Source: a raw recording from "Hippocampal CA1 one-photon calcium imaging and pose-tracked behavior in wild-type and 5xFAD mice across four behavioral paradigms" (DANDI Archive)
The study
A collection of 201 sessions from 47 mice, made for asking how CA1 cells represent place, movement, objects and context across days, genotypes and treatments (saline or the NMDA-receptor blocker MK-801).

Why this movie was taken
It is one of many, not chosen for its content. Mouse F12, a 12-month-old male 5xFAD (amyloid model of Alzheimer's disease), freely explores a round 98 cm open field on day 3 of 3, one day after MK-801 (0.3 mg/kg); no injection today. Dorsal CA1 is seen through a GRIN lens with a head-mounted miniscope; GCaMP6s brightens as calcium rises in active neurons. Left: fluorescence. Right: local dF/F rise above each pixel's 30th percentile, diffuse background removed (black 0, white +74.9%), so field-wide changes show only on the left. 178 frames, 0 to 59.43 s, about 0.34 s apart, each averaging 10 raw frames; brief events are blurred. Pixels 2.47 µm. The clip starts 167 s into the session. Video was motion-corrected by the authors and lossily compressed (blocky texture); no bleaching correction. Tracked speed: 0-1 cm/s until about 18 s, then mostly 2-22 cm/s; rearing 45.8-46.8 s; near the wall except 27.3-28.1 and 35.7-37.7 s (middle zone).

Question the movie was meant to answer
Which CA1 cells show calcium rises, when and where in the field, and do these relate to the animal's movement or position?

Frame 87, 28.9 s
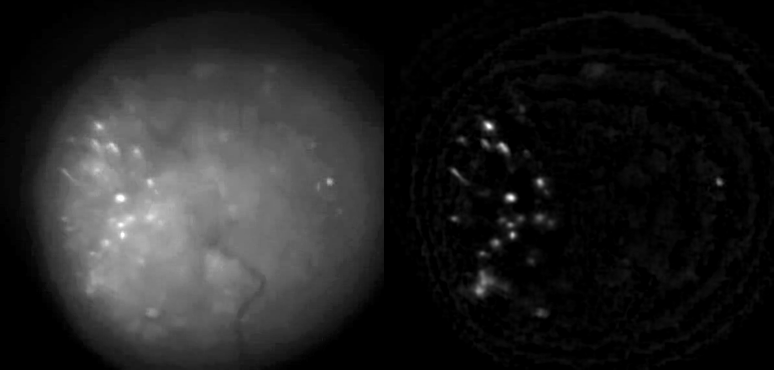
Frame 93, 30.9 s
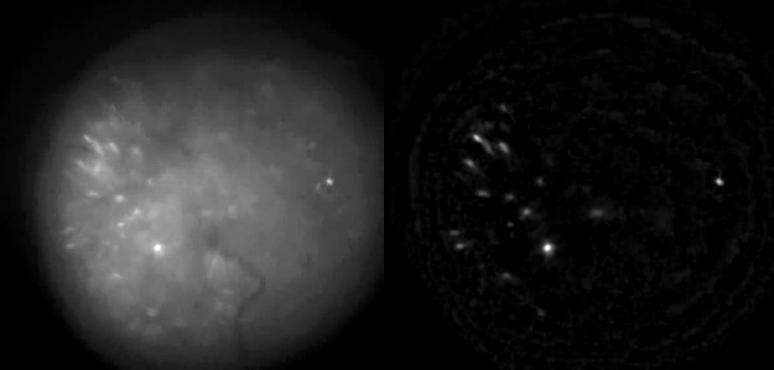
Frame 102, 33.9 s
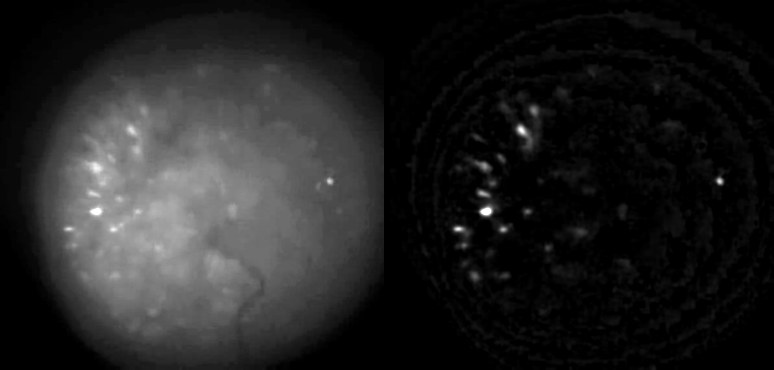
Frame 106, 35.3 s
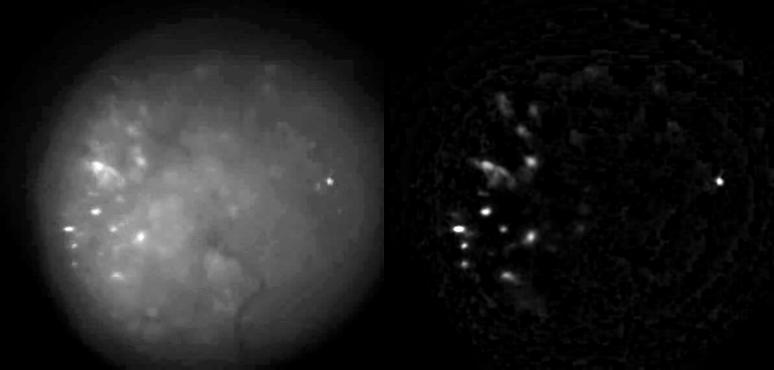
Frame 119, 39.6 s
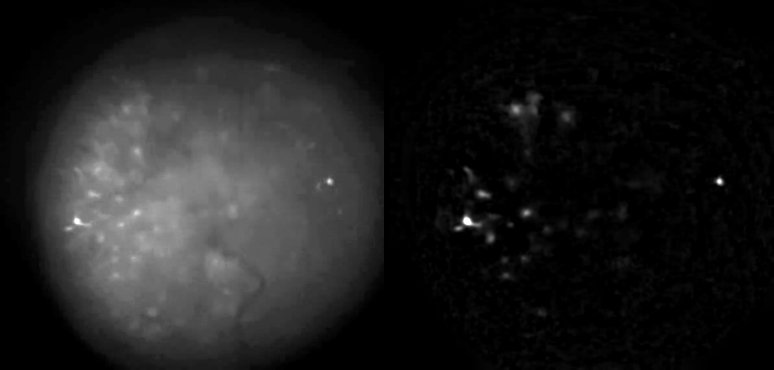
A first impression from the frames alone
One isolated cell ramps up over about 30 s of exploration while its neighbour stays nearly flat. This cell is steady through about 18 s of rest. It starts rising about 3 s after movement begins, climbs to about four times its resting signal by 52 s, and falls only slightly from 57.8 s. Other active cells flare and decay within seconds, so this one works on a different time scale. The local comparison argues against focus, since the neighbour barely changes, and it dips in the 31-32 s pause while the neighbour holds. It does not simply follow speed. It could be an interneuron or neuromodulated cell that integrates arousal, a cell in persistent firing, or a 5xFAD cell with failing calcium clearance. The last two differ in prediction: spiking should leave small fast steps on the ramp, while failed clearance should give a smooth rise and little return at rest.

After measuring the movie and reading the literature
A stepwise rise, not a smooth ramp
One mouse brain cell that seemed to brighten steadily for half a minute after the animal began moving actually rose in about five steps with partial falls between them, most likely because slowly fading signals piled up.

The tests that would settle the cause could not be run: the raw frame rate, the rest of the session, the other days and this cell's own indicator decay were unavailable. What follows concerns one cell in one 59 s clip.

The cell is real. It is a round, soma-sized spot with a short process that brightens with it. It is steady for 18 s of rest, leaves its resting range at 21.5 s, about three seconds after movement begins, and peaks at 51.7 s at 3.8-3.9 times its background-subtracted resting signal. A close neighbour and a third spot stay nearly flat apart from one small neighbour event. Centre and width are stable, so focus and drift are unlikely.

The rise is not a ramp. It has five peaks and partial falls losing 72, 36, 46 and 16% of the rise; by the last frame 56% is gone. The first fall is 54-74% under different background weights. The likeliest explanation, about 70%, is that several episodes of activity added up because the signal fades over about 5 s, as three early falls suggest. Spiking is inferred. Against this, decay constants from 1.5 to 5 s fit equally well, and the faster ones need near-continuous firing. The late decline is slower, and inferred drive is lowest in the first exploration epoch.

A link to speed is weak. Inferred drive correlates with speed (r=0.60 assuming 5 s), but only 0.28 assuming 1.5 s, and 0.29 after controlling for field brightness; the signal itself does not correlate. A leaky integral of speed barely beats shuffled speed.

The cell is the slowest of 75 measurable spots in this movie, where the median decay is 1.4 s. It is less unusual across the dataset: a loose screen found stacked long signals in 56 of 586 spots in five of six movies, but 0 of 135 in H09. Two repeats, one of them wild-type, are clear by eye. With the wild-type cell's 14-15 s decay, that argues against a 5xFAD-specific clearance failure, though genotypes were not compared statistically.

Averaging ten frames blurs fast events and could hide small steps, but cannot make falls lasting seconds. Clipping flattens late peaks but not the fitted course. The 59 s excerpt does matter: with one rest-to-movement episode it can make stacked events look like a trend tied to exploration. One-photon light could mix in overlying signal.

The nearest paper opened reports slow decay of virally expressed GCaMP6s in cortex (PMC4177405). Only this example is new. No source paper was found.

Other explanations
Mechanisms (about 30% together):
1. Continuous firing that changes level, with faster indicator decay (about 10%). For: fits equally well at tau 1.5-3 s. Against: early falls of 4-6 s, though continued firing could produce these.
2. Leaky integration of movement or arousal, about 15 s (about 7%). For: leaky speed R2=0.92. Against: shuffled speed gives median 0.88, p=0.075 (p=0.13 within movement); misses the troughs.
3. Persistent firing (about 5%). For: reported in CA1 slices. Against: partial falls; needs evidence after input ends, not available.
4. Failed calcium clearance, 5xFAD (about 4%). For: slowest decay in this movie. Against: recovery of 54-74% after the first peak; wild-type F41 cell decays over 14-15 s. Two genotypes were not compared statistically.
5. Astrocyte (about 2%). Astrocyte calcium also rises with locomotion. Against: compact round body and stepped rises; no marker.
6. Focus, motion, background or clipping (about 2%). Against: stable fit, flat neighbour, same course with clipped pixels omitted.

Cell type, a separate question: pyramidal cell or interneuron cannot be told. Movement-period activity and isolation hint at an interneuron; discrete steps hint at a pyramidal cell. Neither has a marker.

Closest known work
Nearest: PMC4177405 (passages opened). AAV-GCaMP6s half-decay was 1.8±1.1 s in behaving mouse cortex, slower than Thy1-GCaMP6s, attributed there to expression and buffering. Same: slow viral GCaMP6s signals. Differs: cortex, two-photon; a 5 s time constant is a half-decay of about 3.5 s, at the slow end. Left as new: only this one CA1 example.

- PMC10808551 (passages opened): 63.7% of PV and 56.6% of SOM CA1 interneurons positively speed-modulated; hippocampal interneurons often lack discernible transients. Differs: identified cells, head-fixed.
- PMC12712063 (passages opened): CA1 pyramidal cells with a run-onset jump then ramp down, or a dip then ramp up. Differs: task and repeated trials; ours is one episode.
- PMC7072216 (passages opened): with carbachol, 8 of 35 mouse CA1 pyramidal cells in slices fire persistently beyond 30 s. Differs: slice, drug.
- PMC6428725 (passages opened): CA1 oriens/alveus interneuron calcium during locomotion. Differs: identified cells, GCaMP6f.
- PMC8893713 (passages opened): CA1 astrocyte calcium rises with locomotion. Differs: cell type.
- PMC12405281 (passages opened): 5xFAD miniscope imaging, population measures; no single-cell slow ramp in the passages read.
- PMC12714023 (abstract only): intrinsic persistent firing in CA1 slices.

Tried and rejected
- Focus or motion artefact: rejected by stable fit and flat neighbour.
- Clipping: a fit omitting clipped pixels gives the same steps.
- Background subtraction as the source of the steps: the first fall persists at all ring weights tried, 54-74%.
- Smooth clearance failure: disfavoured by partial recoveries.
- Leaky integrator of speed, time since onset (R2=0.78) and distance (R2=0.81): all mostly capture rest versus movement; leaky speed does not clearly beat shuffles.
- Fixing the decay constant by deconvolution: failed.
- Speed coding as a claim: dropped. It depends on the assumed decay and falls to r=0.29 once field brightness is controlled.
- 5xFAD specificity: not supported; similar stacking in wild-type F41.
- H27 114,115 not counted as a clear repeat, although it passed the loose screen: its background changes more than the cell.

